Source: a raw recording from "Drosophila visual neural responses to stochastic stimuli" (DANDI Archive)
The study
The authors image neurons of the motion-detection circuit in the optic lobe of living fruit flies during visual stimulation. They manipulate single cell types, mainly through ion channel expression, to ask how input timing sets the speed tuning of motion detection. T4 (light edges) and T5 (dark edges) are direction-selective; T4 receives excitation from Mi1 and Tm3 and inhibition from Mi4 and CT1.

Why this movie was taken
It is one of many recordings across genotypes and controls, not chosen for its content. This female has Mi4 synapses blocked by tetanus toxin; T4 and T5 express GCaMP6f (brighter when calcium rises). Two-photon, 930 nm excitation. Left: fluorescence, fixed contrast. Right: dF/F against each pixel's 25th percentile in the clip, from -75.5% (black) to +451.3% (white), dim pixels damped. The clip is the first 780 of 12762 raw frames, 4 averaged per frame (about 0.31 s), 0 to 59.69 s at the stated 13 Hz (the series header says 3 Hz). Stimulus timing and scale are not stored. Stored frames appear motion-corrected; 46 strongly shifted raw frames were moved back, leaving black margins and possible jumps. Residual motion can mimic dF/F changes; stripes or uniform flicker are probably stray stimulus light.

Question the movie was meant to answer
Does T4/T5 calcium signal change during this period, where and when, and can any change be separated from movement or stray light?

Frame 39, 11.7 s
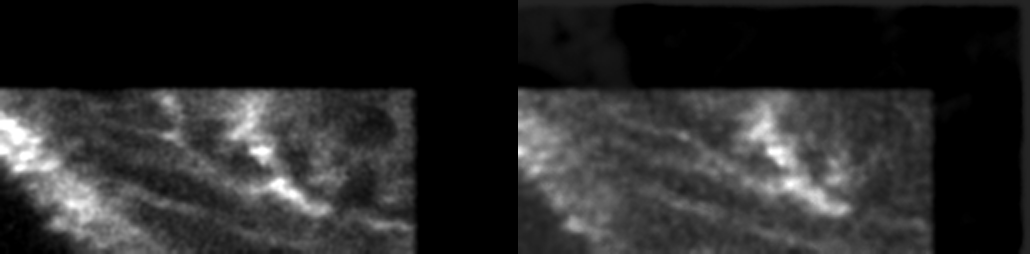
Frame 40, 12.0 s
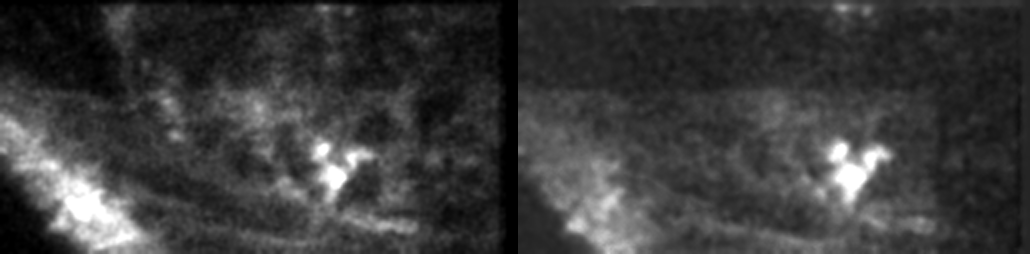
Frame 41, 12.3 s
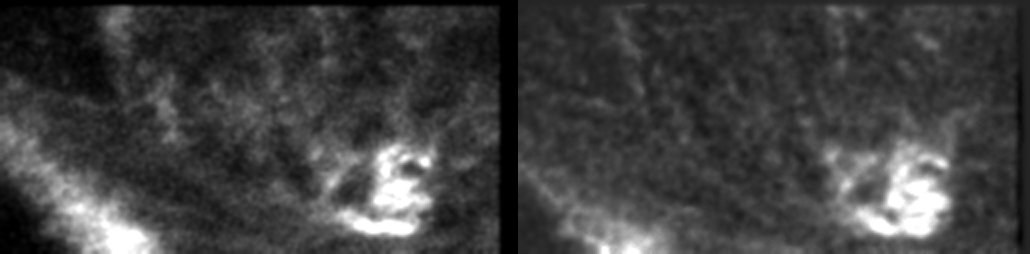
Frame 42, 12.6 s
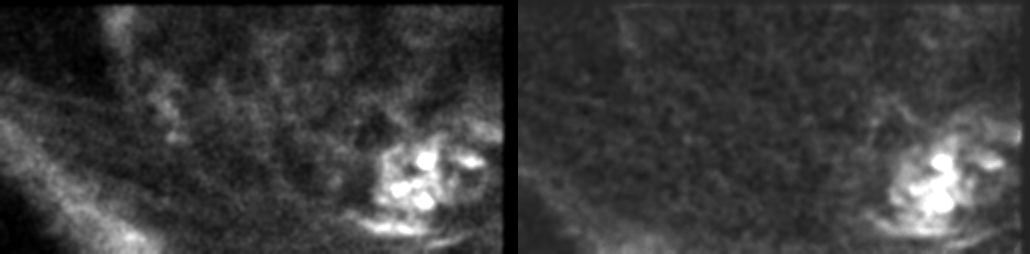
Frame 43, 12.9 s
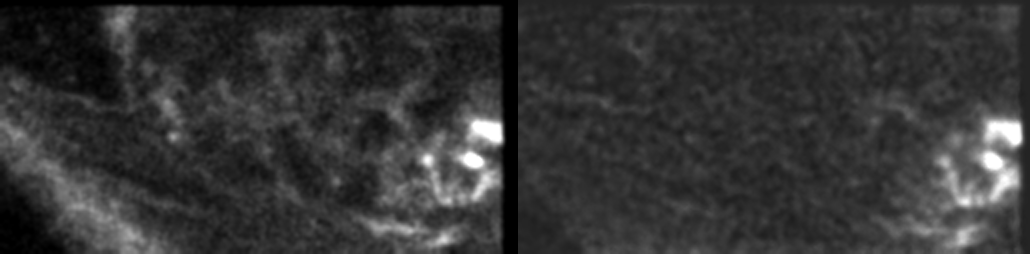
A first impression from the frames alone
The band carries a travelling signal only in the sweeps inferred to be light edges. Seen: the band's brightest part moves in step with the arbors at 11.7 to 12.6 s and again, in reverse, at 34.8 to 36.0 s. It stays near reference in the sweep at 46.8 to 48.6 s and brightens without travelling in the one at 23.4 to 25.8 s. The notes infer rising background light for the first and third sweeps and falling light for the others. Established: T4 prefers light edges and has dendrites in the medulla; T5 prefers dark edges and has dendrites in the lobula. Inference: the band may be the T4 dendrite layer, with the arbors being lobula plate terminals shared by both types. This would let T4 and T5 be separated in a recording where both carry the same indicator.

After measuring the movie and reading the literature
Likely T4 dendrite strip follows light-edge sweeps
In one fly, a strip that is probably the input layer of the light-edge motion cells lit up in a travelling wave in 2 of 2 sweeps when the screen seems to brighten, and of the 2 sweeps when it seems to darken it stayed silent in one but gave a clear, weaker response in the other.

First, what is missing: there is no stimulus log, no anatomical stack and no T4-only or T5-only driver, and frames after 59.7 s are not available. The polarity grouping rests on stray light, and the name of the band on expected anatomy. The source paper could not be opened.

T4 collects its input in the innermost medulla and prefers light edges; T5 collects in the lobula and prefers dark edges; both end in the lobula plate. The first reader proposed that the diagonal strip here is the T4 dendrite layer because it carries a travelling signal only in light sweeps.

In this fly, 2 of 2 rising-light sweeps drive the strip, by 105% and 157%, and the signal runs along it in opposite directions, each time with the arbors. In 1 of 2 falling-light sweeps the arbors respond (+24%) and the strip does not (+1%). In the other falling-light sweep the strip brightens by 74% with little travel. The travel wording therefore survives; light-on, dark-off does not. Frames with comparable shift or poor focus outside sweeps do not show such a rise, although the largest shifts have no quiet match.

The polarity guess is weak in this movie but agrees with the clear light cycle in other flies. A Slo control strip follows polarity in 5 of 5 phases. A second Mi4-blocked fly shows two strong light responses, nothing in a third, cut-off light phase, and dark bumps that depend on background subtraction. Three more movies are unsupportive or cannot be scored. Light preference thus repeats in 2 of 5, travel in 0 of 5.

Neurites on the strip's side are active in both light sweeps and silent in the silent dark sweep. The dark sweep's own neurites leave toward the lower right, seen by eye only.

Could processing have made this? Averaging four raw frames leaves two to four samples per passage, so speeds are rough. In sweep 1, frames 38-40 contain moved-back raw frames, which could distort early positions, but the advance continues in frames 41-43, and sweep 3 has no such margins. The dF/F reference cannot create the effect, since I measured the fluorescence panel. Choosing 60 s limits the count to four sweeps.

T4 dendrites remain the most likely identity (about 75%). This is expected biology, and sorting T4 from T5 by edge polarity is published practice. What is left is one unexplained dark-phase response in one fly.

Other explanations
1. Direction or position rather than polarity. For: only four sweeps, and one dark sweep does drive the band. Against: the two light sweeps run in opposite directions and both drive it; sweep 4 moves the same way as sweep 3 yet does not; Slo control 5 of 5 phases. About 12% as the whole account.
2. T5 dendrites in the lobula: would need the opposite preference. Under 5%, if stray light reports screen brightness correctly.
3. Motion, focus or stray light. Stray-light steps are 2-3% of band baseline; quiet frames of poor focus or similar in-plane shift show at most about +0.24. Under 3% for sweeps 1 and 3; about 15% as a main contributor to sweep 2.
4. Sweep 2 alone: weak T4 dark responses, unlogged stimulus features, out-of-focus T5 neurites, or the Mi4 block. Not separable here.

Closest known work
Nearest opened: PMC7069908 (passages), a review: T4 (ON) connects medulla layer 10, and T5 (OFF) the posterior lobula, to the same four lobula plate layers. Same: it predicts a light-preferring medulla band and mixed-polarity terminals. Left as new: only this particular recording.
PMC13211874 (opened, passages): ON and OFF edges in four directions are shown first and T4/T5 GCaMP6f terminals are sorted by contrast and direction selectivity. Same: separating T4 from T5 under one indicator. Differs: uses terminals, blocks C2/C3.
PMC5582866 (not opened, abstract): T4 ON-selective, T5 OFF-selective.
PMC5047565 (not opened, abstract): retinotopic T4/T5 terminals in the lobula plate.

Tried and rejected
In-plane motion as the main cause of the sweep 2 signal; poor focus as its main cause; stray light as the cause of band signals. Band travel in other movies: delays noisy or drift-contaminated, not used. Correlation of neurite patterns between sweeps: uninformative, at most 0.36 against 0.28 in quiet windows. Line ROI on the sweep 4 lower-right neurite: missed a visible case, so not used. First band script crashed on the silent sweep. The first submission called the 83284 dark bump weak support; the unsubtracted trace does not show it.

